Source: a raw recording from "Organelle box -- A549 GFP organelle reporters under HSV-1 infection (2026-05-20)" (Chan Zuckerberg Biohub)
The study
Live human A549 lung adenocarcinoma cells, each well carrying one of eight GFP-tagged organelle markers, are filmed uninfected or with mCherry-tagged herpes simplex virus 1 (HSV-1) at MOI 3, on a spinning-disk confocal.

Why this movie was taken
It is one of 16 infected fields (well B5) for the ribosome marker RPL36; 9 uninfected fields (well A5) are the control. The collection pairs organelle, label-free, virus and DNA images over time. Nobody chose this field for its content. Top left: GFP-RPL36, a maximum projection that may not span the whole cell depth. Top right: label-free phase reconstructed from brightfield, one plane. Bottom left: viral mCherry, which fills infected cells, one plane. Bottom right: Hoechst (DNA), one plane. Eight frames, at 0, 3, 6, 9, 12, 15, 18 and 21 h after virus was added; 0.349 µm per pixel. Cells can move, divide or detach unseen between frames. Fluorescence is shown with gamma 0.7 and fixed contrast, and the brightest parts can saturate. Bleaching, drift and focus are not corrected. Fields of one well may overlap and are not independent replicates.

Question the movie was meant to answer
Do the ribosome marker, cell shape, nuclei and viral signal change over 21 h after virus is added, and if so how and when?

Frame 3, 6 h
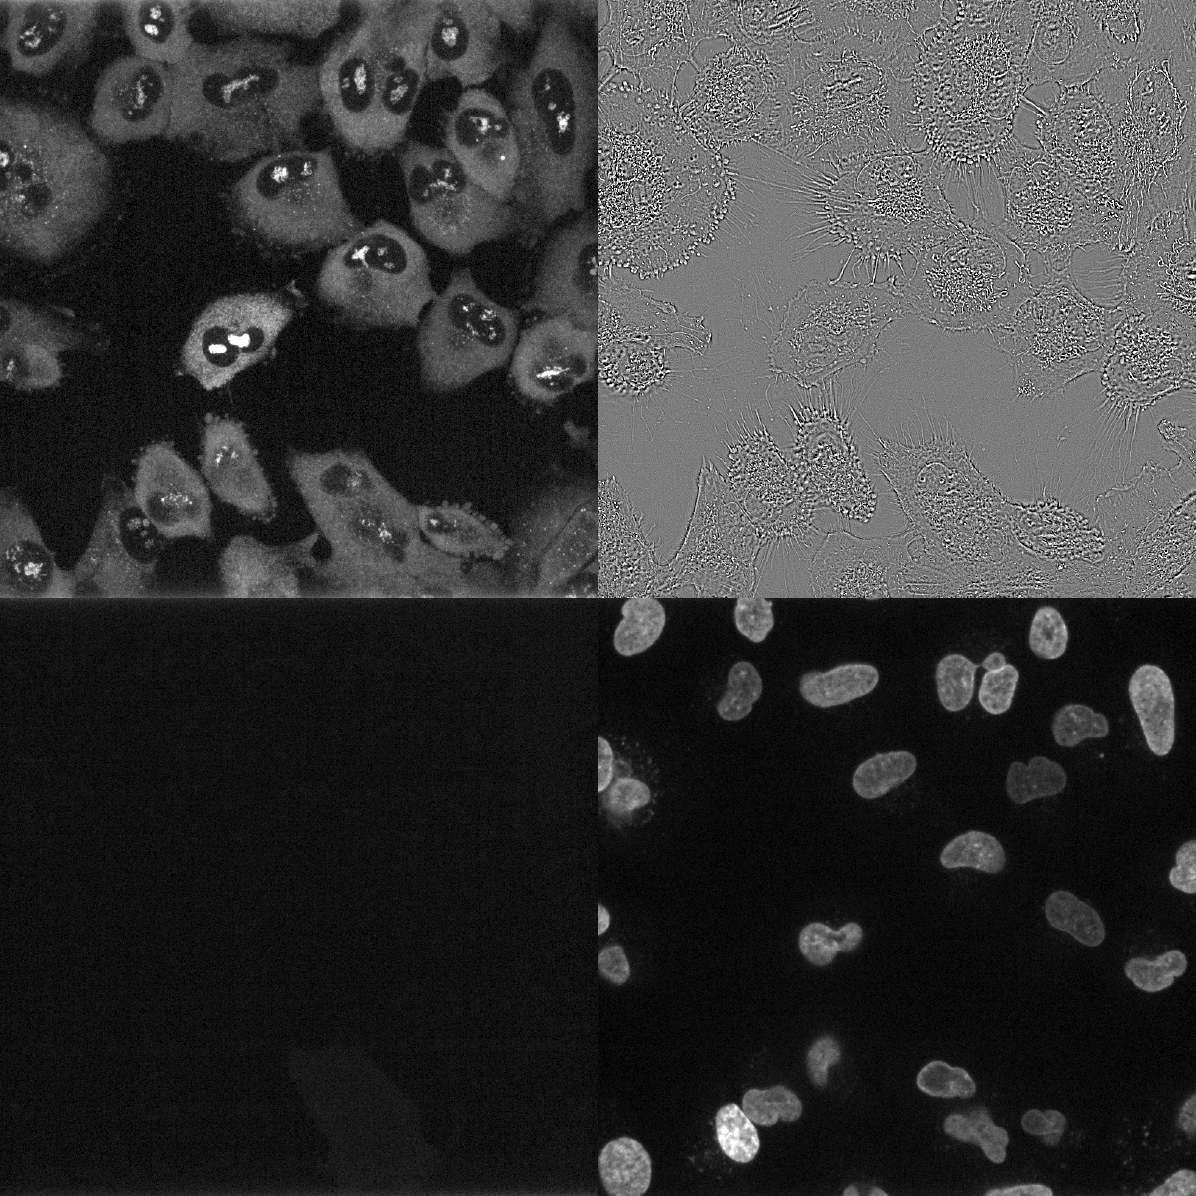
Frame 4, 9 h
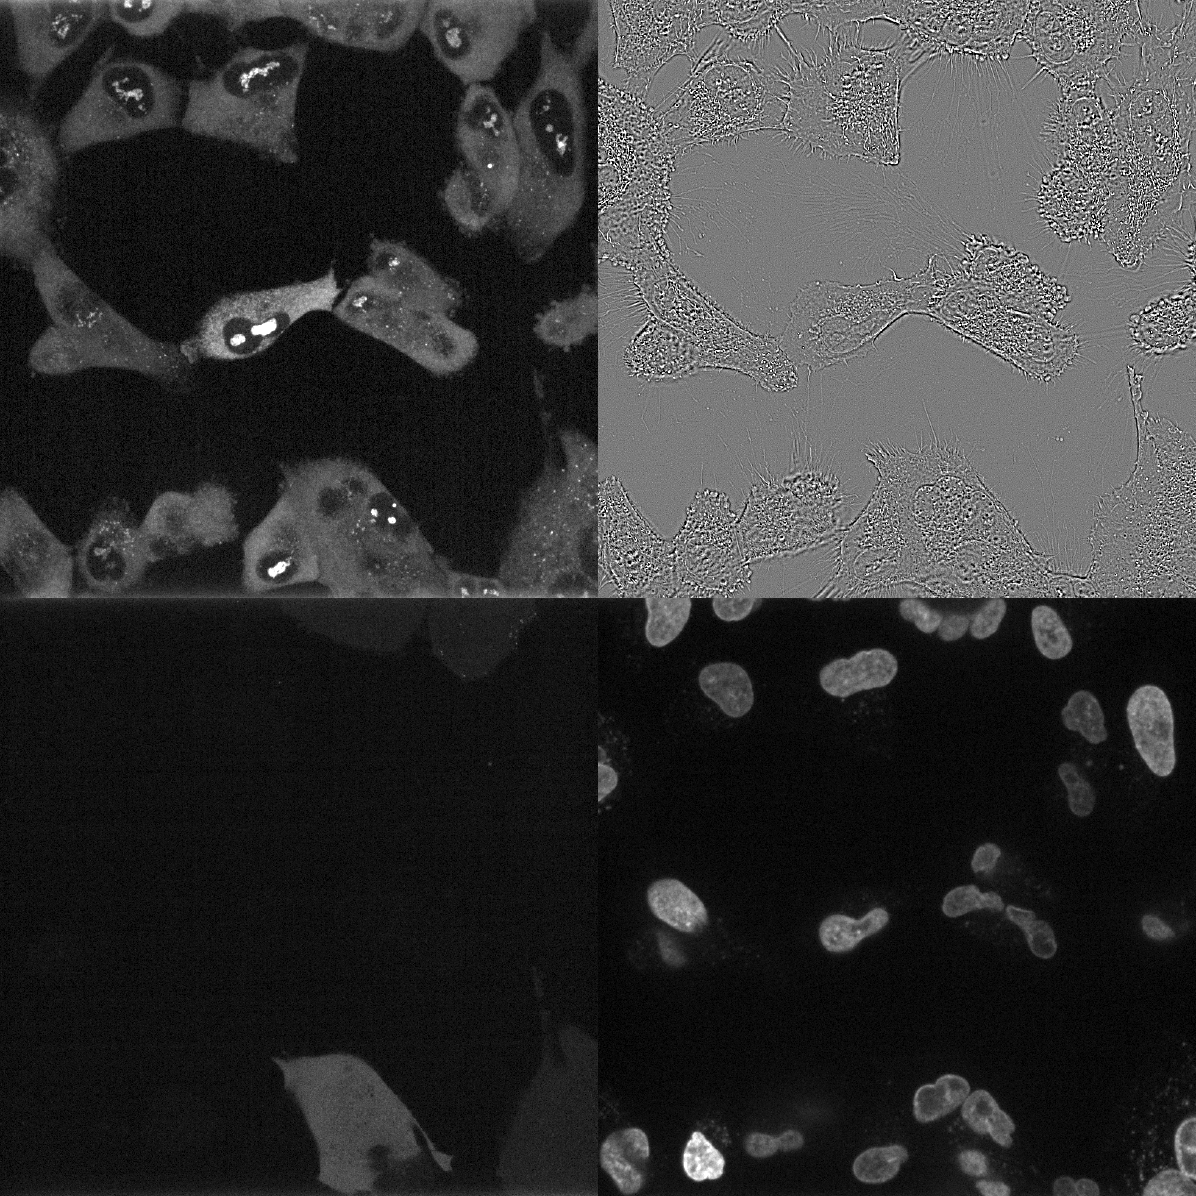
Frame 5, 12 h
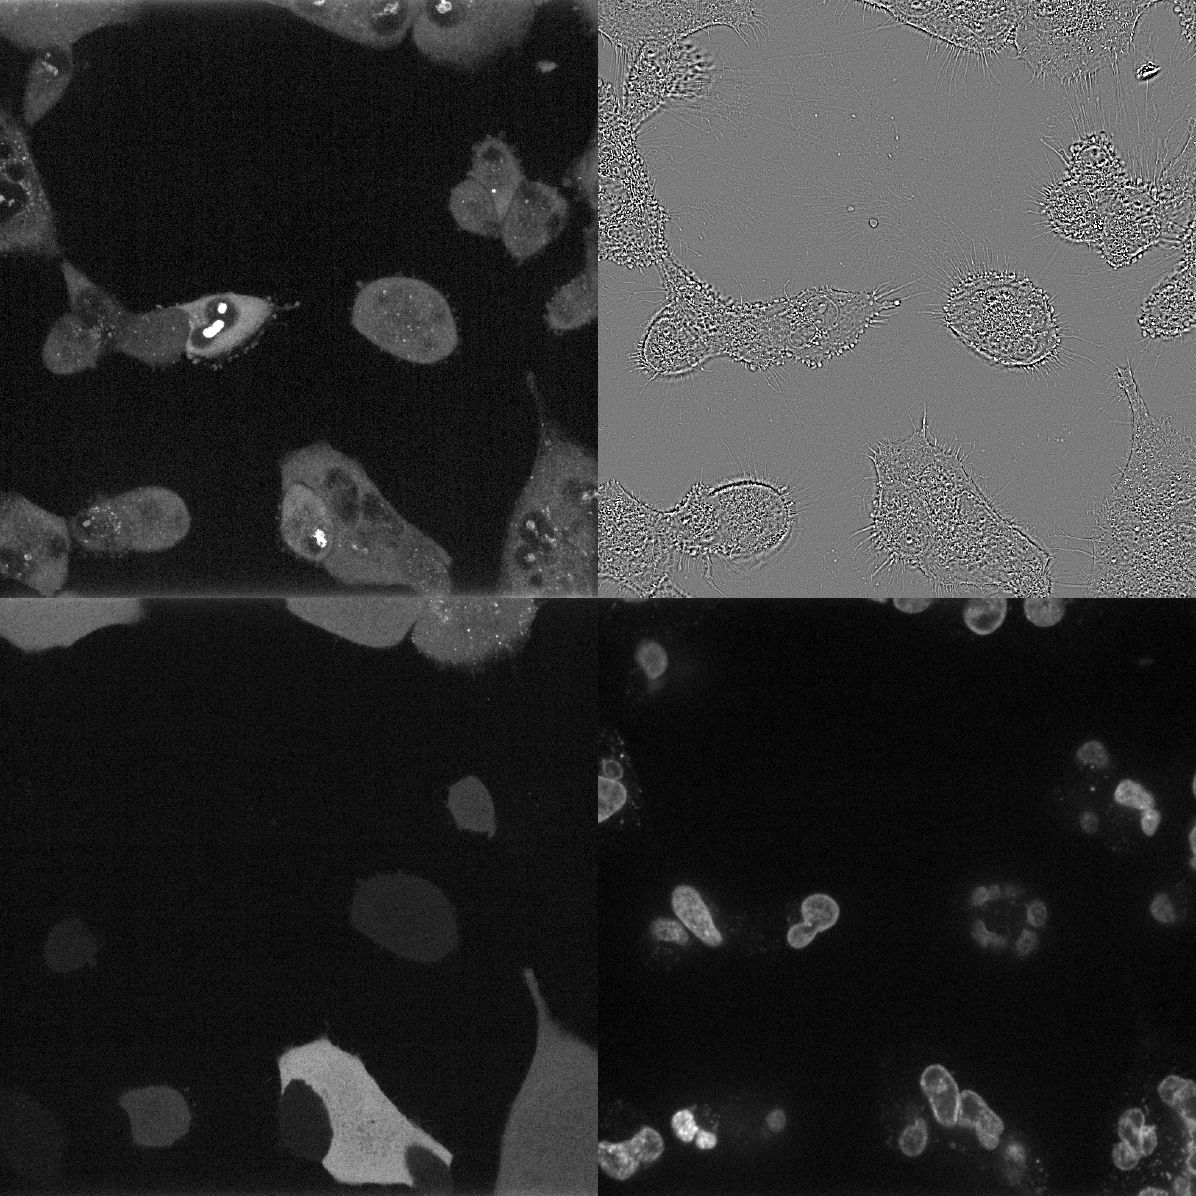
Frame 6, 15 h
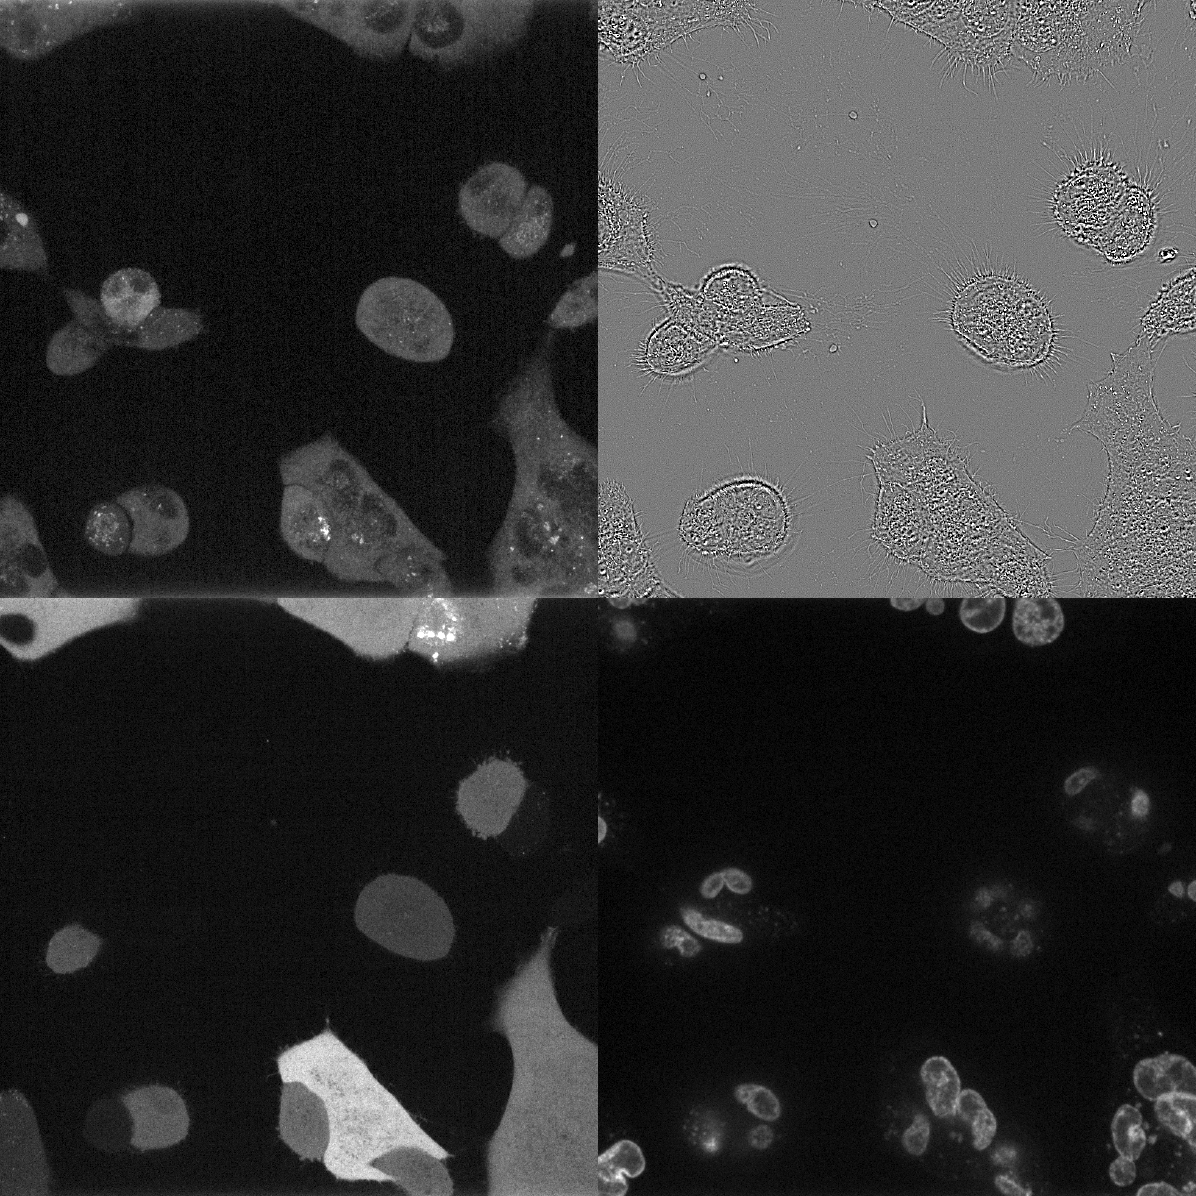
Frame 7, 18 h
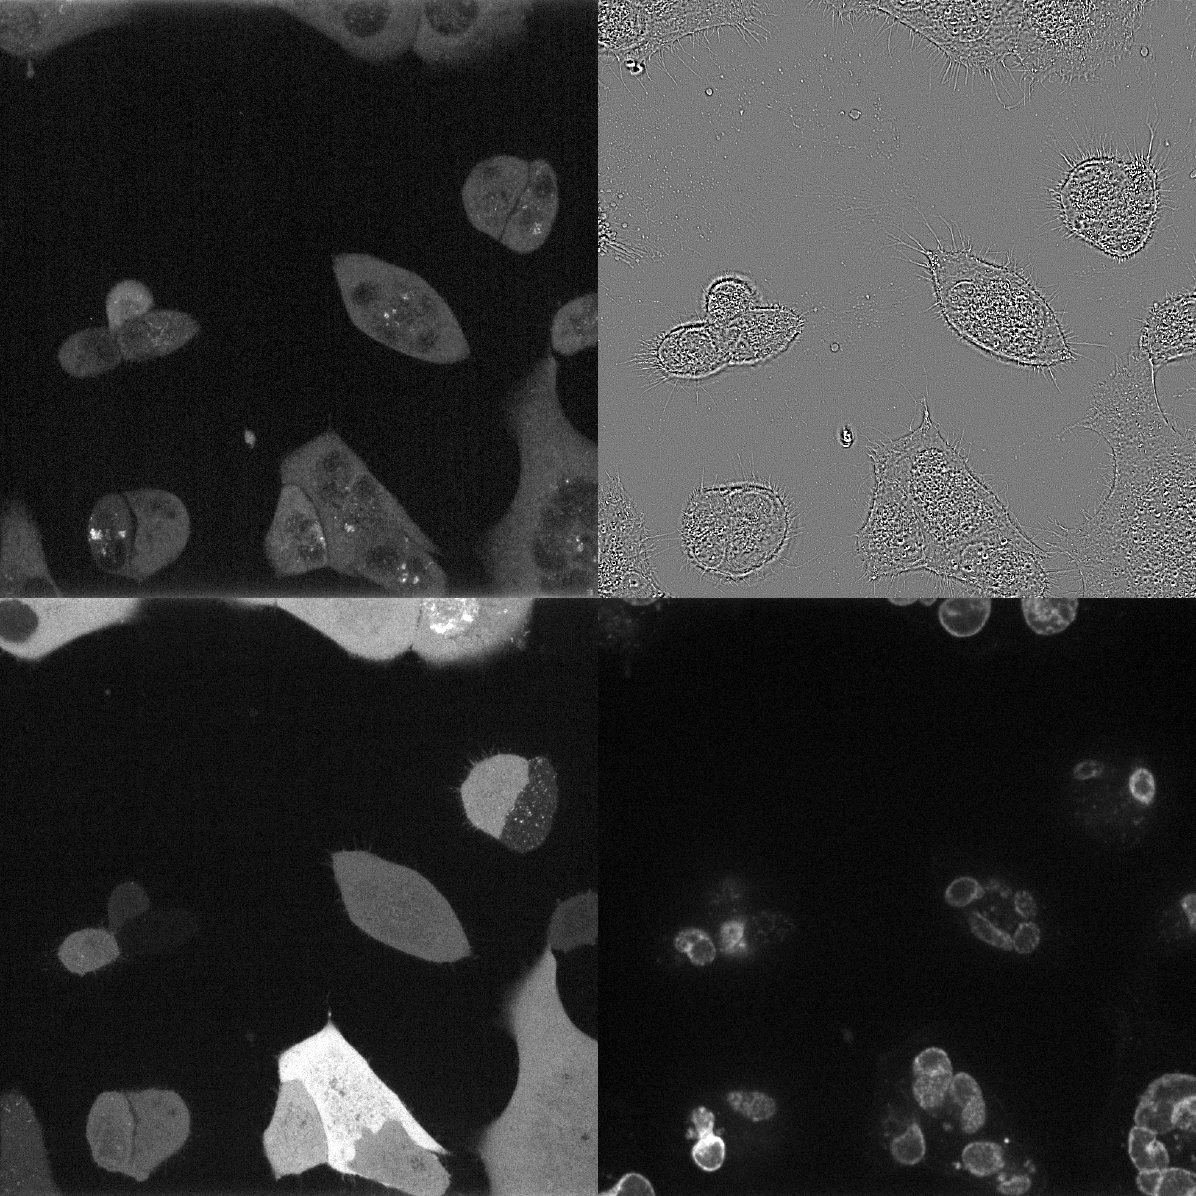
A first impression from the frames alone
Cells that stay flat switch on viral mCherry early and strongly, while cells that retract early stay dim or late. Seen: the first infected cell, the top-edge cells and the lower-right cell stay broad and become the first or brightest mCherry cells. The left cluster, lower-left cells and central group contract by 6-12 h, before or with only faint reporter, and mostly remain weaker to 21 h. Early retraction is therefore not simply a readout of how far viral expression has gone. A rounded cell filling a single confocal plane should not look dimmer merely because it is thick. Inference: retraction may mark a different course of infection, such as an early host defence or stress response, stronger host shutoff or stalled late expression, or productive cells may actively keep their adhesions. Counterexample: one upper-right rounded cell becomes bright, so this is at best a tendency in a small sample.

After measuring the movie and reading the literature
Flat cells look brighter, but retraction doesn't predict it
In this field the cells that stay flat do light up with viral protein first, but across four fields of one well we found no sign that a cell's size at 12 hours predicts how bright it will be at 21 hours (48 cells), or when a still-dark cell will light up (26 cells), although a modest effect and anything earlier than 9 hours remain untested.

What could not be tested comes first. The claim concerns retraction at 6-12 h, but cells were not tracked at 6 h and only 14-15 could be followed from 9 h. No volume signal or host-response marker exists here. The tests below therefore mostly concern area at 12 h.

The first reader's contrast is present early in the main field: at 12 h five flat cells have mCherry 0.15-0.40 and nine compact ones 0.00-0.10. By 21 h they overlap, 0.34-0.91 against 0.03-0.88. All five flat cells touch the border, and a compact neighbour reaches 0.88.

Across 61 tracked cells in four fields of one well, area at 12 h did not detectably predict mCherry at 21 h (rho 0.12, CI -0.18 to 0.40, n=48; within-field 0.19, p=0.21). A modest effect remains possible.

One measurement supports the reader: larger cells at 12 h have earlier onset (within-field rho -0.38, p=0.010, n=49), with the same sign in 4 of 4 fields. But 23 of 59 cells were already on at 12 h. Among those still off, where prediction can be tested, the relation is absent (-0.02, p=0.94, n=26), as it is per nucleus (-0.09). The 15 h area of non-edge cells also favours the reader (0.54, n=17) but weakens per nucleus (0.23). This looks like a same-time link involving larger, often multinucleate cells; the cause is untested, and the small sample cannot exclude prediction.

Compact cells are not uniformly restricted: 13 of 31 end above median mCherry, and five of the ten brightest had been compact. Still, 8 of 31 stay near dark against 2 of 27 larger cells (p=0.09). A restricted minority is possible, not shown.

At field level, GFP-covered area falls from 0.70 to 0.38 between 3 and 9 h, starting before clear reporter, and rises in both uninfected fields. Per cell, only 6 of 14 shrink over 20% from 9 to 12 h and 12 of 45 from 12 to 15 h. Later re-spreading occurs in 28 of 52, and its link to reporter rise is weak (within-field 0.30) and lost in non-edge cells (0.12). Area and mCherry at 21 h are linked overall (within-field 0.41) but not in B_5_8 (0.01).

Single-plane mCherry, a GFP projection, border cuts and unblinded hand segmentation could shift these correlations, although severalfold differences between adjacent cells are unlikely to be optical.

The record has no paper. The nearest study opened, PMC5676043, tested size and roundness at infection in live cells and retained other predictors; PMC10374626 found no size correlation in fixed cells. What remains here is a set of numbers from one well, with no established new effect.

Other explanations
1. Early retraction marks a restricted course (first reader). For: 8 of 31 compact vs 2 of 27 large cells stay near dark (p=0.09); 1 of 8 near-dark cells re-spread vs 10 of 17 and 17 of 27 brighter ones. Against: 13 of 31 compact cells end above median and 5 of the ten brightest were compact; 2 near-dark cells were large. No host marker. About 15%.
2. More nuclei make cells larger and brighter. For: area-onset disappears per nucleus; B_5_6 falls 0.68 to 0.04. Against: nuclei vs mCherry 21 h only rho 0.20, p=0.12, and -0.01 among multinucleate cells; the 5-nucleus oval is 0.22. Mononucleate onset within-field -0.21 (p=0.34, n=24) does not settle it. About 15% as sole cause; likely a contributor.
3. Imaging or segmentation. Single-plane mCherry, a GFP projection that may not span the cell, border truncation, blurred Hoechst in round cells, unblinded hand seeds. Neighbouring cells in one clump differ severalfold, so optics are unlikely to make the main contrast, but could weaken or inflate rank correlations. About 10%.
4. Dose or secondary infection: not testable.

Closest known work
All opened in passages, not in full.
PMC5676043 (opened), nearest: live tracking of HSV-1 reporter infection; cell size and roundness at the time of infection were among features tested, while cell cycle, velocity and local density were retained. Same: does earlier shape predict viral expression. Differs: initiation, shape at infection; here area at 9-15 h and level to 21 h in A549. It also cites endpoint work by others linking cell size and shape to infection.
PMC10374626 (opened): fixed cells; cell size showed no correlation with HSV-1 gene expression; one smaller, rounder HeLa subpopulation had higher viral expression. Differs: no tracking.
PMC7948757 (opened): staged live reporters; rounding usually begins when late gC appears. Differs: here field-wide retraction precedes a reporter whose promoter is unknown to us.
PMC10317221 (opened): VP22-null virus replicates without rounding, so cytopathic effect and yield can be uncoupled. Differs: mutant, population level.
PMC6570482 (opened): variable onset and rate, and a rare abortive antiviral group; no shape test in passages read.
PMC5962101 (opened): HSV-1 syncytia.
Left as new: only the tracked numbers in this unpublished dataset, and no established effect.

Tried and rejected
Seedless watershed over-split cells; replaced by hand seeds, with visibly bad areas blanked by eye, unblinded. First correlation pass stopped on an error.
Withdrawn from my first draft: that nearly every cell retracts, and that re-spreading tracks reporter. Area ratio 21/15 h vs mCherry rise was pooled rho 0.44, but within-field 0.30, p=0.038, and 0.12, p=0.71 in 17 non-edge cells; vs mCherry level it is 0.02 at 15 h and 0.20 at 21 h (p=0.87, 0.15), and negative in multinucleate cells (-0.33, -0.18, not significant).
Other results: non-edge area at 15 h vs mCherry 21 h is positive (0.54, p=0.026, n=17; 0.23 per nucleus) and all-cell 0.23, p=0.087, which favours the first reader; other fields large vs small at 12 h p=0.054. Non-edge area 12 h vs onset -0.43, p=0.18, n=13. Area at 9 h vs mCherry 21 h -0.13 (n=14), vs onset -0.22 (n=15). Circularity and solidity at 12 h 0.04 and 0.01, with bad segmentations not excluded. Area x mCherry 0.48 is circular. Many correlations were run, uncorrected. mCherry saturation up to about 1.5-2% of pixels at 21 h may compress the brightest cells' ranks.

